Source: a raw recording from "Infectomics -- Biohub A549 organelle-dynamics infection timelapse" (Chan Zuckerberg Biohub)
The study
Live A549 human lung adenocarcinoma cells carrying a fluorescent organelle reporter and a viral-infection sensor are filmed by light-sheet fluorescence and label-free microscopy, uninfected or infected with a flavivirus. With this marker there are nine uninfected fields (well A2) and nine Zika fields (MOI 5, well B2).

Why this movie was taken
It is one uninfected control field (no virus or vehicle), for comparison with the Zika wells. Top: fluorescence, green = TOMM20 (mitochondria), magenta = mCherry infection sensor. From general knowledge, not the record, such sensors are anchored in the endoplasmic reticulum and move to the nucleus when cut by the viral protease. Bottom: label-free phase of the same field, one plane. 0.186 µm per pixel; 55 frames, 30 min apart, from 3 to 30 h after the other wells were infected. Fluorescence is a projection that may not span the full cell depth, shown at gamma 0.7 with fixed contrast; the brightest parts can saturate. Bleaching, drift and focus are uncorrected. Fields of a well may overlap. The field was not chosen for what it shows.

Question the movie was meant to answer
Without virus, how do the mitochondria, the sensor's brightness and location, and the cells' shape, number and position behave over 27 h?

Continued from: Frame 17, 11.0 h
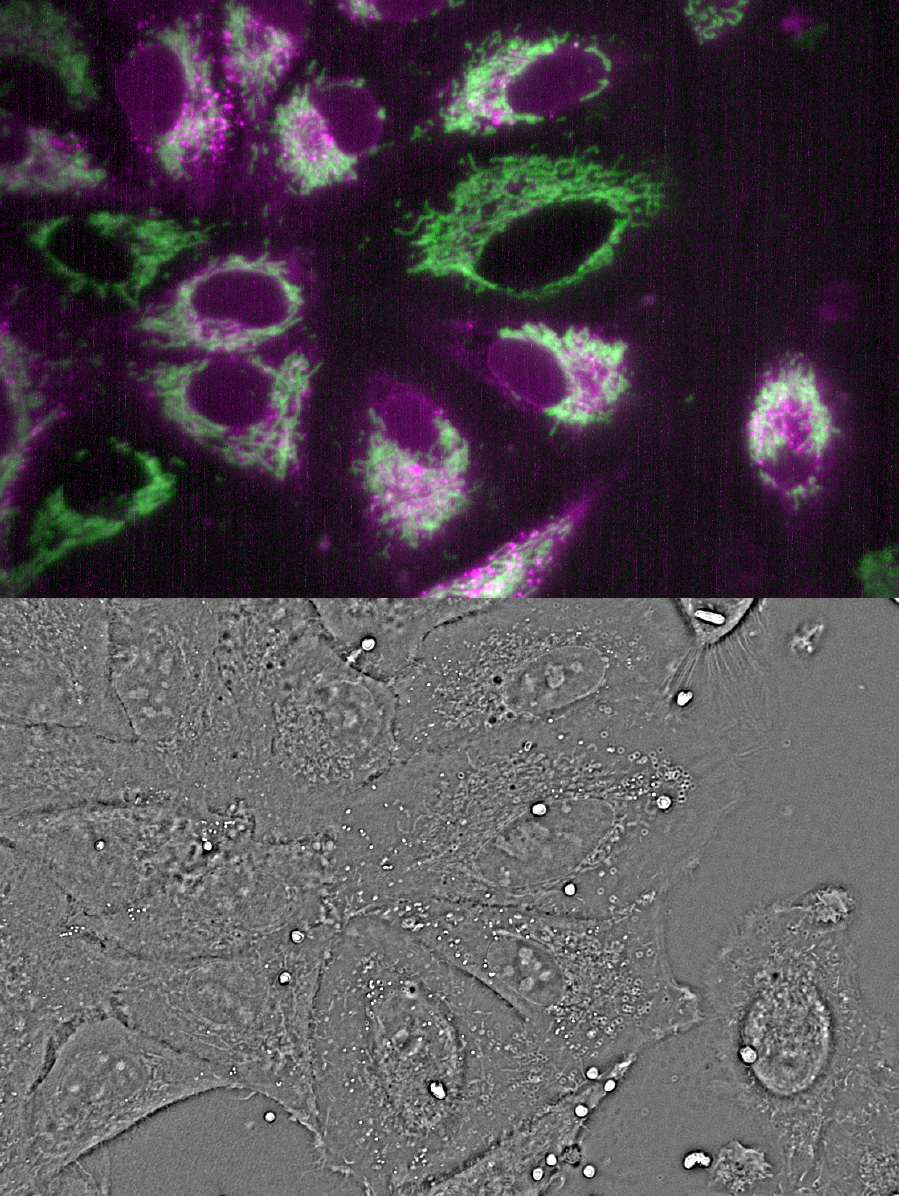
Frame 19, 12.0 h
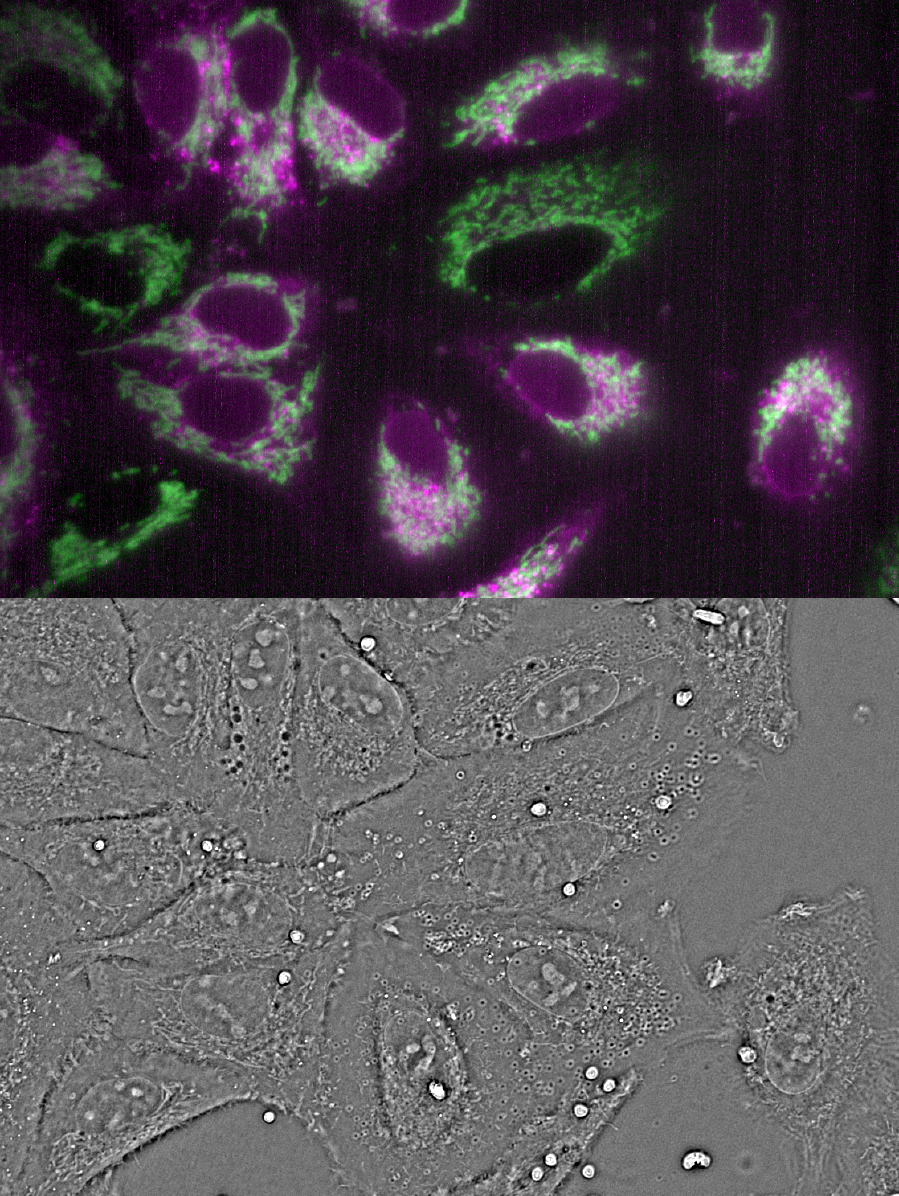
The cells mostly re-spread and crawl, and none visibly divides or dies. The upper-right edge cell pushes a ruffled front back over its retraction fibres by 11.5 h and shows one nucleus cupped by mitochondria at 12.0 h. The withdrawal that suggested mitosis at 11.0 h may therefore have been a transient contraction, although a division outside the field could also have left this cell as a daughter. The isolated cell flattens, and its mitochondria slide off the nucleus to one side. Thin processes now bridge it and the upper central daughter.

At the top left, the cell that earlier sent a ruffled edge into the gap squeezes down between the upper-left cell and the top cell's lower daughter. Its mitochondria, sensor puncta and dark vesicles were in view at 11.0 h, before the nucleus appeared at 11.5 h, so most of this cargo leads the nucleus. The upper paired cell draws its mitochondria into a tapered tail, favouring two cells over one binucleate cell. The wide-nucleus cell's mitochondria look shorter, through fission or focus.

Nuclear haze tracks each cell's sensor level, staying near-absent in low-sensor cells, which supports a baseline pool.

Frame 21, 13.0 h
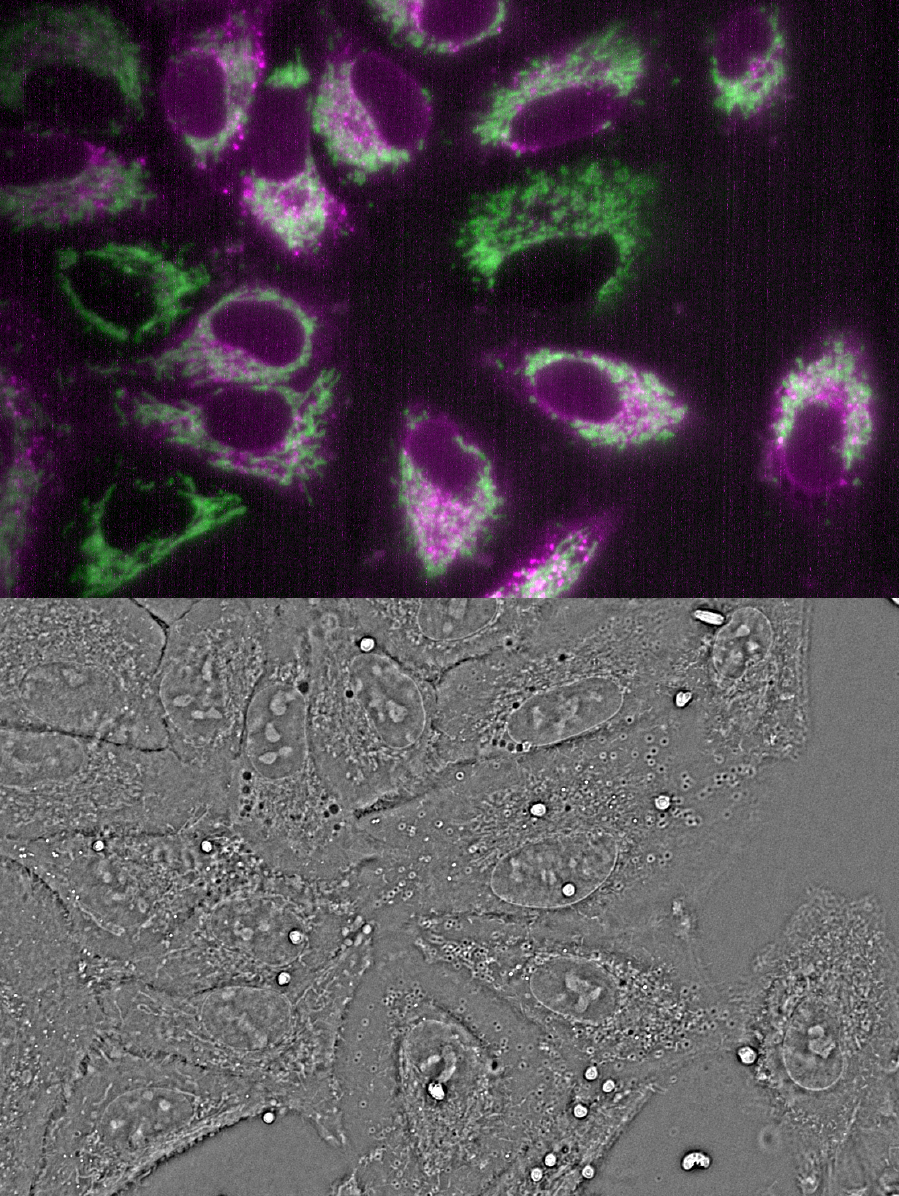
The top-left cell keeps squeezing between its two neighbours, and its organelle order becomes more pronounced. Its nucleus advances relative to both neighbouring nuclei, with dark vesicles and a compact pouch of mitochondria and sensor ahead of it. By 13.0 h only a small mitochondrial patch remains behind, probably in its narrowing rear.

The upper central daughter stretches into a spindle, still pointing a tapered end at the isolated cell, so contact probably stabilizes its axis. The upper paired cell's mitochondrial tail shortens, while the lower low-sensor sister reorganizes its mitochondria from a clump into strands framing the nucleus. The wide-nucleus cell's mitochondria look shorter and softer as its nuclear outline sharpens in phase, so a focal shift may exaggerate any fission.

Nuclear haze stays steady and low-sensor nuclei remain dark, again consistent with a baseline pool; no cell divides or dies.

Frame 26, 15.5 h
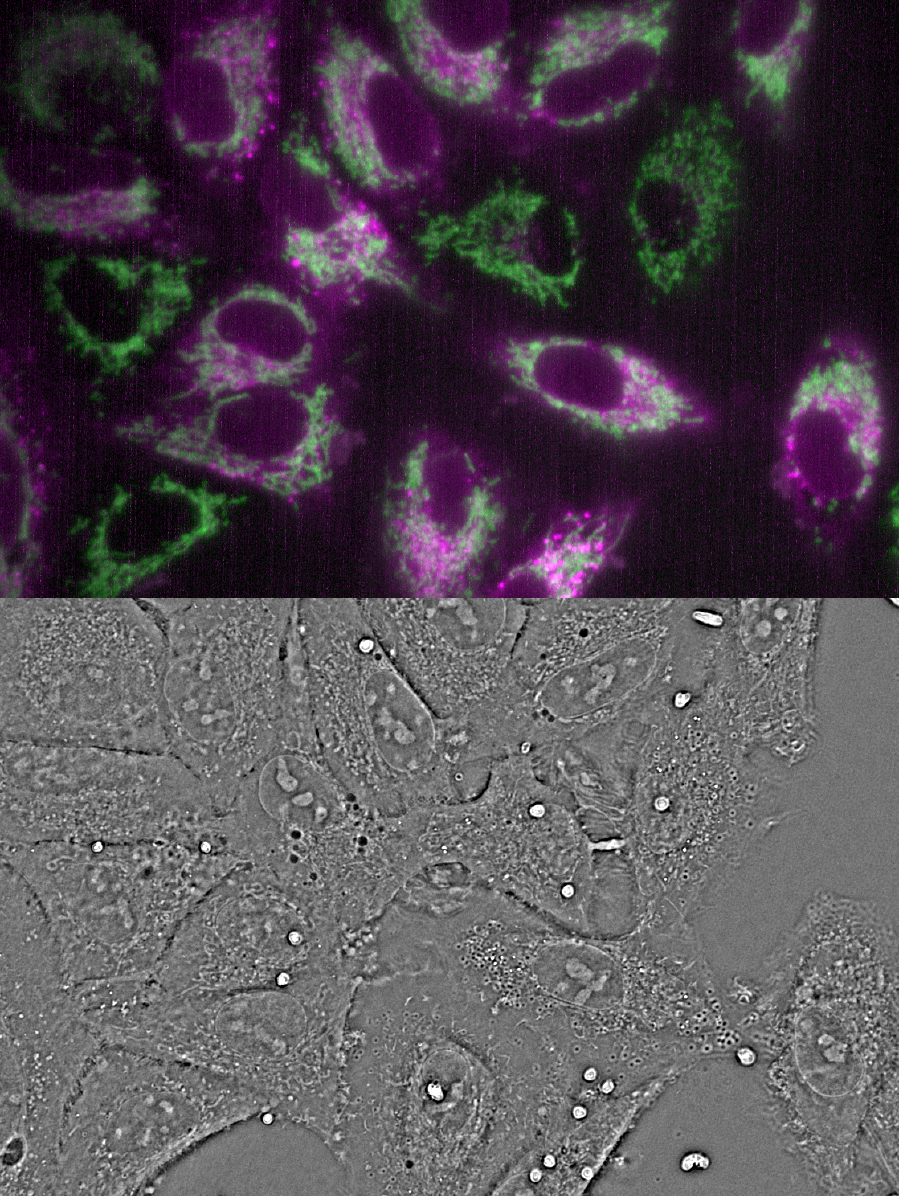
The wide-nucleus cell divides, ending its long interphase. Through 14.5 h it stays spread, with mitochondria extending round more of its nucleus. By 15.0 h it has contracted into a spindle on retraction fibres, its mitochondria scattered as dots, and by 15.5 h there are two flattening daughters. A short bar between them is probably the cytokinetic bridge. Mitochondria are already tubular in the left daughter but remain shorter in the right, so fusion or focus differs between them. The dots appear only with mitosis, so the softer look at 12–13 h was probably mostly focus. Both daughters inherit the parent's low sensor level and dark nuclei.

The squeezing cell's nucleus clears its two neighbours and rounds up, probably as lateral compression is relieved. Its mitochondria–sensor pouch still leads, while the trailing patch stretches forward along the nucleus. In the lower central daughter, mitochondria ring the nucleus at 14.0 h, then flank it.

No nucleus clearly gains sensor, and no cell visibly dies.

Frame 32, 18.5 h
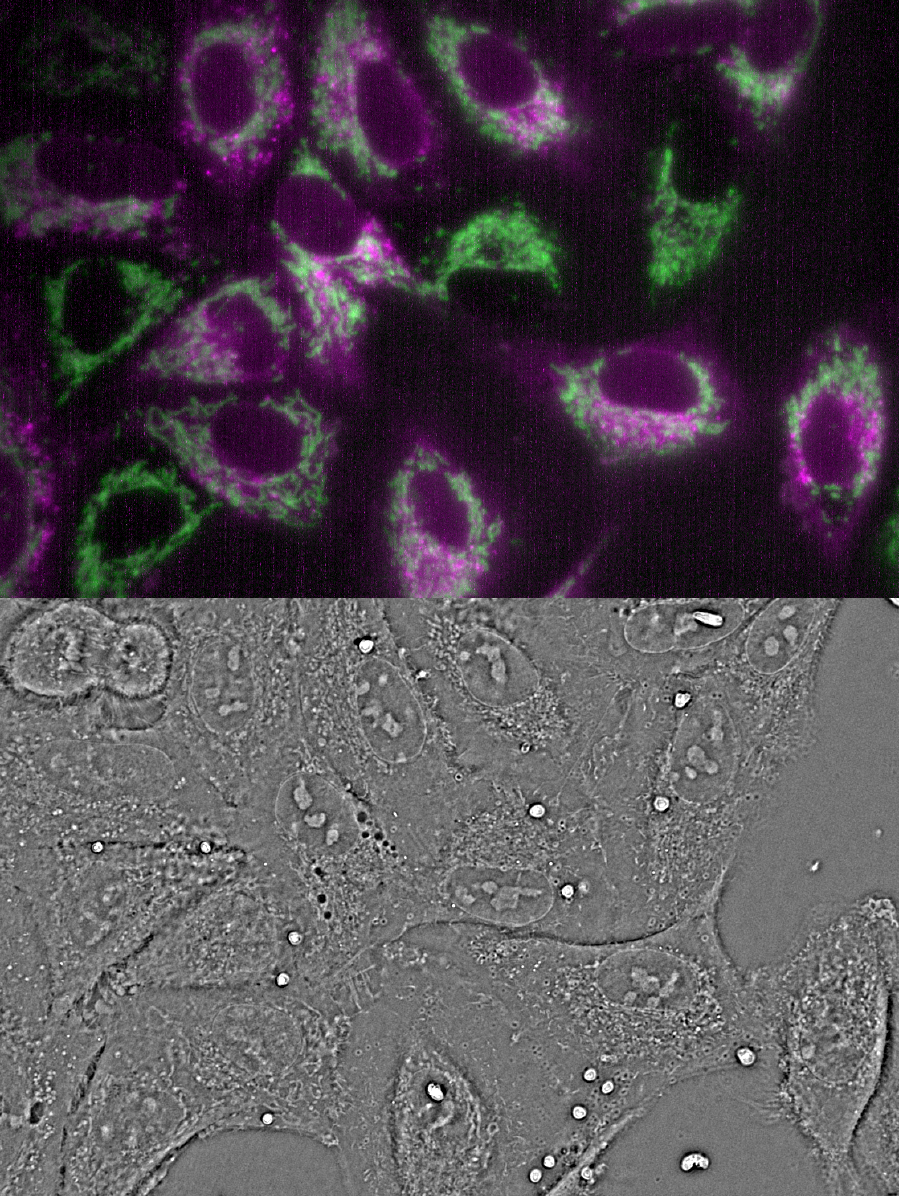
The wide-nucleus cell's daughters re-establish interphase polarity while the upper-left cell appears to divide. In the left daughter, the nucleus moves to the lower margin beside a tightening border as mitochondria gather above it. In the right, the nucleus moves the opposite way and mitochondria collect below, now as a denser network. Centrosome-based microtubules and actin forces on the nuclei could explain this. The bar between them shortens to a small remnant by about 17.5 h and is scarcely visible at 18.5 h, consistent with abscission or bridge retraction, which cannot be told apart here.

The broad upper-left cell is flat at 18.0 h but two rounded lobes joined at a waist at 18.5 h, probably cytokinesis. Its TOMM20 is already dim while it is flat, perhaps from low expression or local focus, and falls further as it rounds, probably because it then stands above the sampled depth.

The upper central daughter withdraws its taper and packs mitochondria and sensor beneath its nucleus. The squeezing cell's leading pouch splits into two arms, perhaps probing alternative paths. The bottom cell leaves the field, trailing a thin process. Nuclear haze still shows no protease-like rise.

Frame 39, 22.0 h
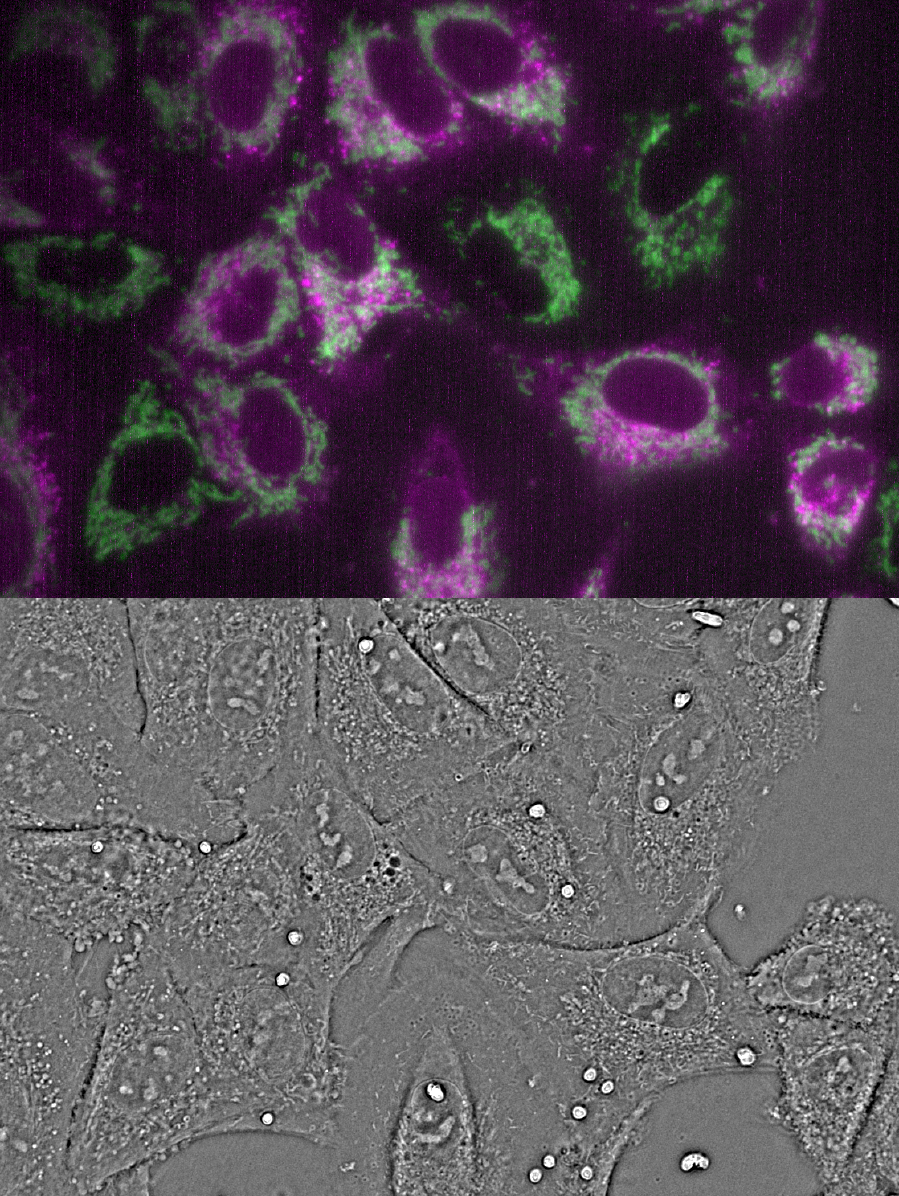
The isolated right-hand cell divides, and the upper-left division suggested at 18.5 h is confirmed by two flattening daughters at 19.0 h. The isolated cell rounds up on retraction fibres by 19.0 h and becomes two cells by 20.0 h. While it is round, its sensor-hazed nucleus gives way to a dark core among scattered mitochondria and sensor puncta. Nuclear-envelope breakdown probably disperses the soluble nuclear pool, while chromosomes and spindle exclude organelles. Puncta cluster centrally in both daughters at 20.0 h. In the upper one they move aside with the mitochondria by 21.0 h, exposing a hazed nucleus; in the lower one they still overlap it. Haze thus returns after mitosis without virus, consistent with a baseline pool.

The upper-left daughters brighten only slightly as they flatten and stay TOMM20-dim, as their parent was before it rounded. Low reporter expression or local focus therefore fits their dimness better than cell height. The squeezing cell's two arms merge back into one pouch, so that split was transient. The wide-nucleus cell's left daughter turns its nucleus diagonally as mitochondria swing to its side.

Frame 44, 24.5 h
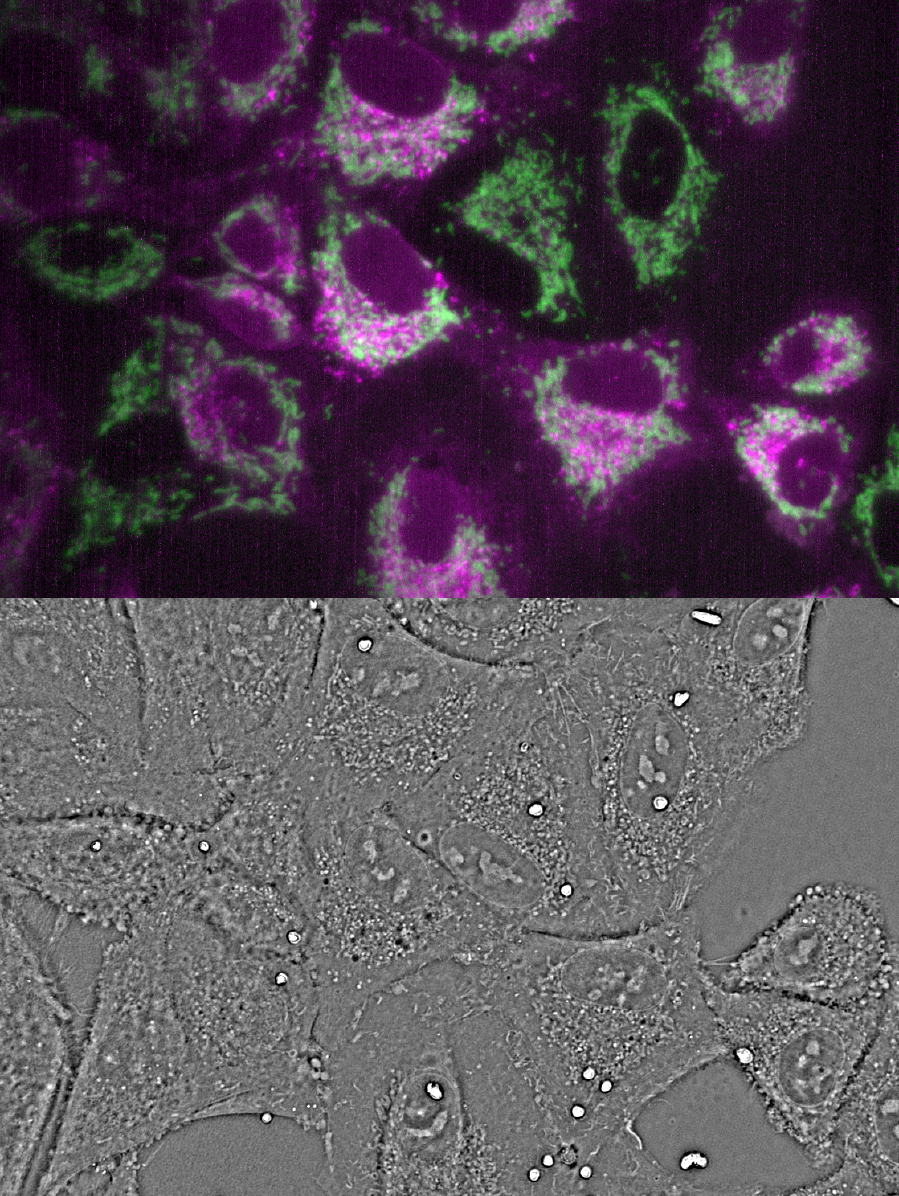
The upper of the two paired cells, now beside the squeezing cell, divides quickly. It draws in behind a smooth margin by 23.0 h, blebs vigorously at 23.5 h, forms two small bodies by 24.0 h and is flattening as two mitochondria-bearing daughters by 24.5 h. Its partner keeps its own intact nucleus, so the pair is two cells, not one binucleate cell. Blebbing alone could have meant apoptosis, but paired, re-spreading daughters make it cortical blebbing, probably during cytokinesis. Its signal fades while it is most contracted, perhaps because it stands above the sampled depth.

As it contracts, the squeezing cell broadens into the space and its nucleus widens, consistent with further relief of lateral compression. The isolated cell's lower daughter moves most sensor and mitochondria to one side, exposing a hazed nucleus as its sister did earlier; a few puncta still overlie it.

The wide-nucleus cell's right daughter extends mitochondria around its nucleus, while the left fans its network away from its nucleus. Networks stay tubular and low-sensor nuclei stay dark. The left-edge cell draws in behind a thick smooth margin by 24.5 h, opening a gap; it may be rounding for mitosis.

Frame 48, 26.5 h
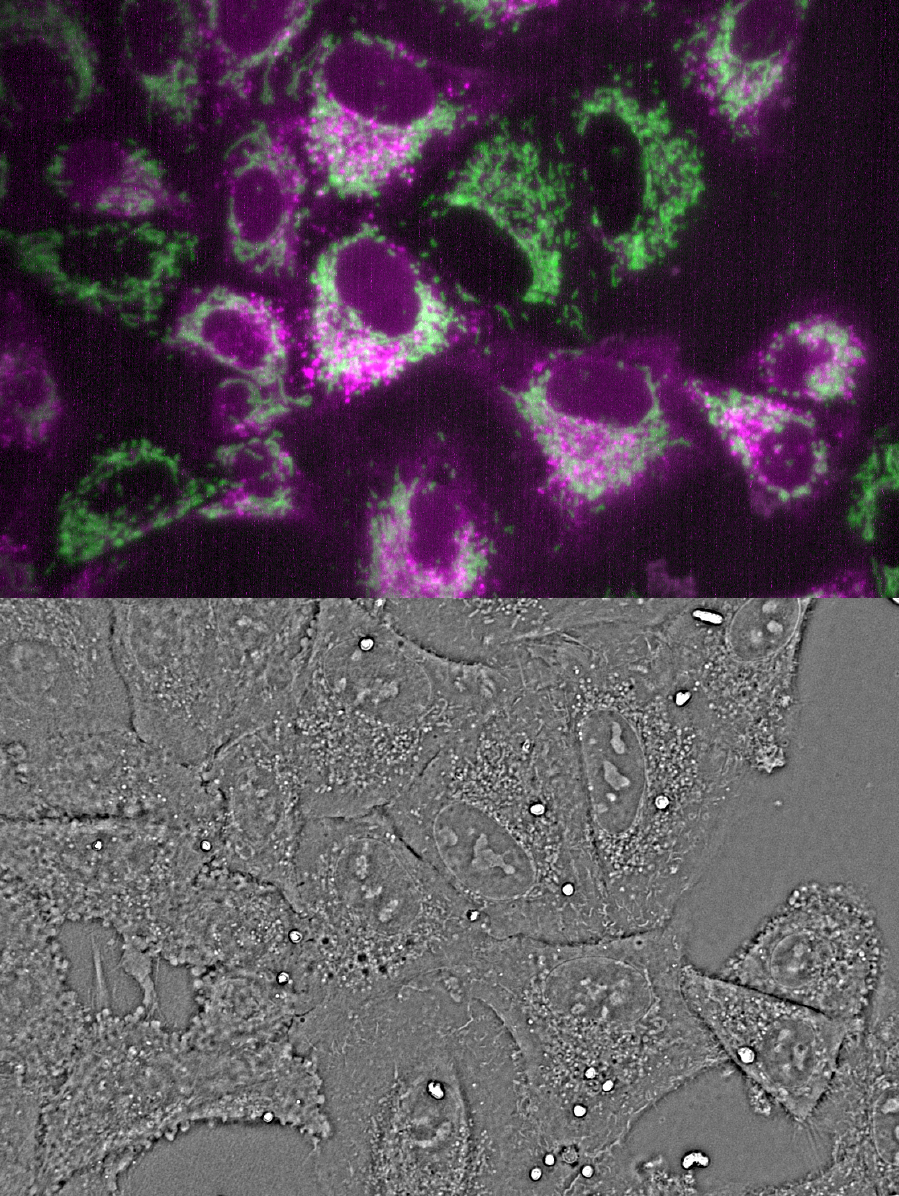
The lower paired cell divides about two and a half hours after its partner, and the left-edge cell divides too, so proliferation continues late in the control field. The paired cell contracts by 25.0 h, when its hazed nucleus gives way to a dark core ringed by mitochondria and sensor puncta, and it is a smooth sphere by 25.5 h. It blebs vigorously at 26.0 h and by 26.5 h is two small daughters with short mitochondrial networks. Its fluorescence again fades while it is rounded, supporting the 24.5 h idea that mitotic cells stand above the sampled depth. Faint haze already shows in the daughters, consistent with the baseline pool re-entering.

The left-edge cell is rounded at 25.0 h and two sensor-bearing bodies by 25.5 h, so its withdrawal was mitotic. An upper-left cell also rounds at 25.5 h; by 26.0 h it has re-spread with a nucleus about half its former area (roughly 70 against 140–160 µm²), so it probably divided with its sister mostly outside the field.

The earlier sisters move apart as their nuclei grow. The adjacent low-sensor cell draws its mitochondria around its nucleus as its neighbour contracts. In the wide-nucleus cell's right daughter, the nucleus shifts toward its sister and mitochondria collect on the opposite side.

